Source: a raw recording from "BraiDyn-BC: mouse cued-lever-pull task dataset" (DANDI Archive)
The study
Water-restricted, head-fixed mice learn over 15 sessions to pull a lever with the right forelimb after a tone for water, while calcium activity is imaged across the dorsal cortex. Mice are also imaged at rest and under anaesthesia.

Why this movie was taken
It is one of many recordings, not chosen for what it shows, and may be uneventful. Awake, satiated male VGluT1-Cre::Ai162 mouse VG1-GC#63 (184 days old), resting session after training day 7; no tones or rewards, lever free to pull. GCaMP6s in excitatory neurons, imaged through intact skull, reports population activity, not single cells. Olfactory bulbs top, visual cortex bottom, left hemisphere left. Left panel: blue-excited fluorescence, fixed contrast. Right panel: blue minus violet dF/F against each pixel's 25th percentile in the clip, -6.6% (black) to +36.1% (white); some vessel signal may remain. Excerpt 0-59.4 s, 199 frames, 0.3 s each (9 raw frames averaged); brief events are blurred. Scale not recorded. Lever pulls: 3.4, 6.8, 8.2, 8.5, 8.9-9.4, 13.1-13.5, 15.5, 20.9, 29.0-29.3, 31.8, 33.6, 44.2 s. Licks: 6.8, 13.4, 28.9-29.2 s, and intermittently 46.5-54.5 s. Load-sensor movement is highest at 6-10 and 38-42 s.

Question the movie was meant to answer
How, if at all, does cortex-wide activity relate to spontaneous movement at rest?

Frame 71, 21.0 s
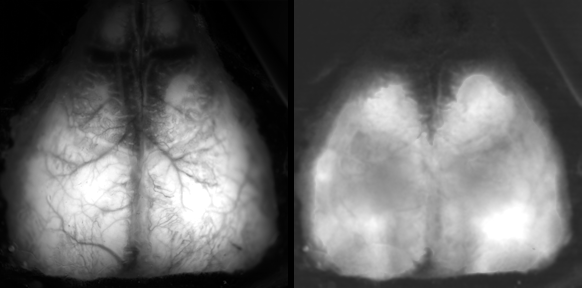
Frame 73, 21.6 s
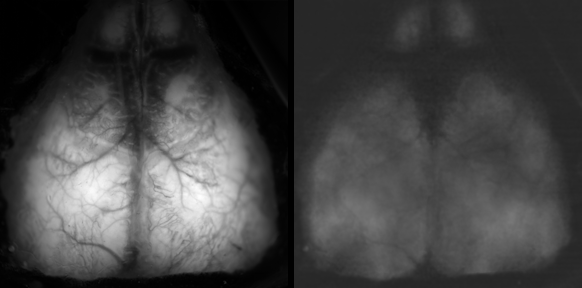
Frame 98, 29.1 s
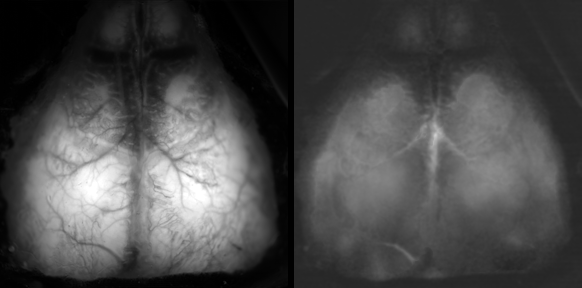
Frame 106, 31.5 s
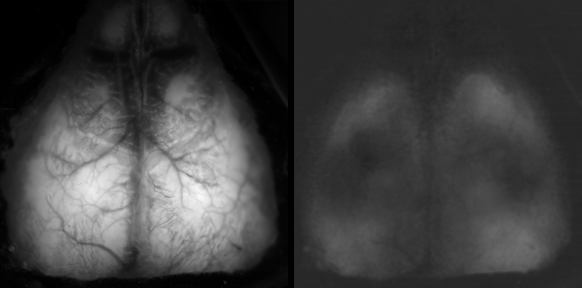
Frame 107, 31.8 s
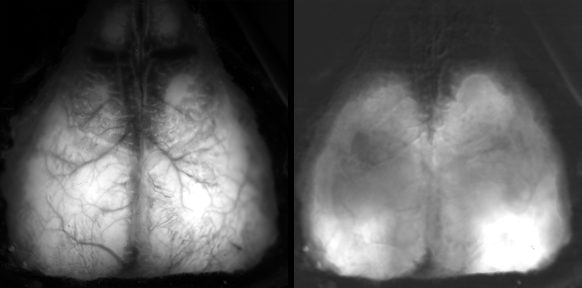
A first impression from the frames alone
Pulls at 20.9, 31.8 and 33.6 s set off abrupt cortex-wide bursts that peak in right posterolateral visual cortex. Frames: posterior cortex goes from weak or low to the strongest response at 21.0, 31.8 and 33.9 s, with the right focus near or at the display ceiling. Limb/trunk somatosensory cortex stays weakest, and everything collapses within about 0.6 s. The bursts at 31.8 and 33.9 s are only about 2 s apart, and the second is still large, so there is little sign of refractoriness. Nothing visual is presented, and load-sensor movement is low at 20-22 s, so neither a stimulus nor vigorous movement explains the site. Inference: candidates are an arousal or pulvinar/thalamic drive reaching posterior cortex, an eye movement or blink tied to the pull, or an excitability-related burst in a Cre-driven GCaMP6s line. The near-matched decay after each burst suggests a brief extra event on the right. The summary's report of the same bias eight days earlier makes chance unlikely.

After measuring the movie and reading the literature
Brief cortex-wide bursts, some without lever pulls
A resting mouse's whole cortex lit up three times for well under a second, most strongly at the back and each time with a tiny lever pull, but in the same mouse eight days earlier 7 of 18 such bursts came with no recorded pull within half a second, so a recorded pull is not required.

What cannot be tested comes first: onset order at 30 Hz, paw and eye movement during bursts, and electrical activity. Cause and mechanism therefore stay open.

The three bursts are real. In one or two 0.3 s frames posterolateral cortex climbs from near or below baseline to 34, 36 and 31% on the right and 27, 30 and 26% on the left; frontal and lateral cortex rise too and limb somatosensory cortex is weakest. Blue fluorescence alone shows them and the image does not shift. The fall, tau near 0.5 s, looks like indicator decay after a brief event (inference).

Could processing have produced them? Nine-frame averaging blurs and hides order but would not create a 30% bilateral rise. The 25th-percentile baseline sets amplitude, not timing. Display clipping exaggerates the right focus. Excerpting matters most: each clip is one minute of a 10-minute rest (or 30-minute task) session, so rates are not session rates.

The right-sided focus is a 5-7 point excess on a bilateral event (correlation 0.94); the posterior peak at 7.8 s is left-dominant. A mild right-side gain is possible.

'Pulls set off' is too strong. Here 3 of 3 bursts have a pull within 0.5 s, but 9 of 12 pulls have no posterior burst. In the same mouse eight days earlier 11 of 18 bursts are near a pull and 7 are not; 5 of those 7 are about 2 s or more from any pull onset. Pull-linked and pull-free bursts do not differ detectably in size, and their maps correlate 0.96, as label shuffling predicts. Against my reading, coincidence on day 1 exceeds chance at 0.3 and 0.5 s (11 against 5.6 expected, p=0.0003), though not at 0.75 or 1.0 s, and pull-free bursts may hide small twitches. I also expected bursts in quiet periods; load-sensor data do not show that. Another mouse has 0 of 5 bursts near a pull and a third has no bursts. In all, 16 of 30 bursts in six clips from four mice are near a pull.

I favour spontaneous synchronous bursts that often coincide with a pull in this mouse (55%) over movement- or arousal-evoked bursts (35%).

The nearest paper opened, Steinmetz 2017, reports brief, large, bilateral flashes in GCaMP6 mice, mostly anterolateral, without obvious behaviour. What is left as new is the posterior maximum and pull coincidence in this cross. The dataset paper says its animals lacked such activity, in a supplement I could not see. These clips deserve checking against that statement; they do not disprove it, since physiological synchrony could also give large transients.

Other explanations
1. Movement/arousal or reafference-evoked burst (about 35%). For: 3/3 here and 11/18 on day 1 near a pull. Against: 7/18 without one, indistinguishable in size and map; 9 of 12 pulls here without a posterior burst; at the strongest movement (38-42 s) PL is only about 10-15% and broad. Subthreshold paw movement (<1 mm lever travel) would rescue this rival.
2. Eye movement, blink or visual input (about 7%). For: posterior focus near visual cortex. Against: simultaneous frontal and lateral activation. No eye video here, untested.
3. Haemodynamic, motion or display artefact (<3%). Against: present in blue alone, no shift. Clipping does exaggerate the visual contrast of the right focus.
4. Fixed right-sided window or baseline effect as cause of the bursts (<5%). R>L in 11/11 pull-linked and 6/7 pull-free strict day-1 bursts, and R/L sd ratio is 1.04-1.13, so a mild right gain is real or optical. Against a fixed focus: L>R at 7.8 s here and -7.6 at 49.2 s in the day-2 task.
'An extra brief event on the right' is not needed: both sides rise in the same frame and decay together. 'Little refractoriness' is uninformative: 2.1 s spacing exceeds the 0.5-1 s refractory period of known flashes.

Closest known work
Nearest opened: PMC5604087 (Steinmetz 2017; passages). Same: brief, large (>10% dF/F), stereotyped, nearly bilateral widefield flashes at 0.1-0.5 Hz in GCaMP6 mice, including 1/5 Slc17a7-Cre;Camk2a-tTA;Ai93. Differs: theirs favour antero-lateral cortex, are usually weak or absent in visual cortex, and show no obvious behaviour. Left as new: posterior maximum, coincidence of some bursts with pulls, and occurrence in VGluT1-Cre::Ai162 mice, a cross not mentioned in the passages read. No LFP here, so identity with their events is untested.
PMC9671502 (opened, passages): slow activity before self-initiated lever pulls in Ai93/Ai94 mice; visual cortex weakest; no single-trial posterior bursts in the passages read.
PMC5550430 (abstract only): drug-induced interictal events in V1 of awake mice; no drug here.
PMC5401891 (abstract only): slow waves recruiting at least 50% of imaged cortex under anaesthesia and sedation; also says slow waves occur in resting wakefulness.
PMC13738511 (2,000-character record opened): resting rotational modes and cued pulls; no bursts described.
PMC11136495 (opened by terms): no relevant passage found.

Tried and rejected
- Fixed right bias: rejected, sign flips.
- Haemodynamic or motion cause: rejected.
- 'Recorded pulls are necessary or sufficient': rejected by 7/18 pull-free day-1 bursts and 9/12 burst-free pulls here.
- 'Bursts favour quiet periods' (my first draft): not supported, dropped.
- 'Long pulls mostly lack bursts' (my first draft): in this clip burst-free pulls include many very short ones too, dropped.
- Map r 0.93 from the loose detector, which mixes frontal and posterior flashes: replaced by 0.96 from the strict detector with a shuffle and a non-burst control.
- Stronger right bias with pulls: 4.0 against 1.9, p=0.18, not claimed.
- Pull-link significance depends on window: holds at 0.3 and 0.5 s, lost at 0.75 and 1.0 s.

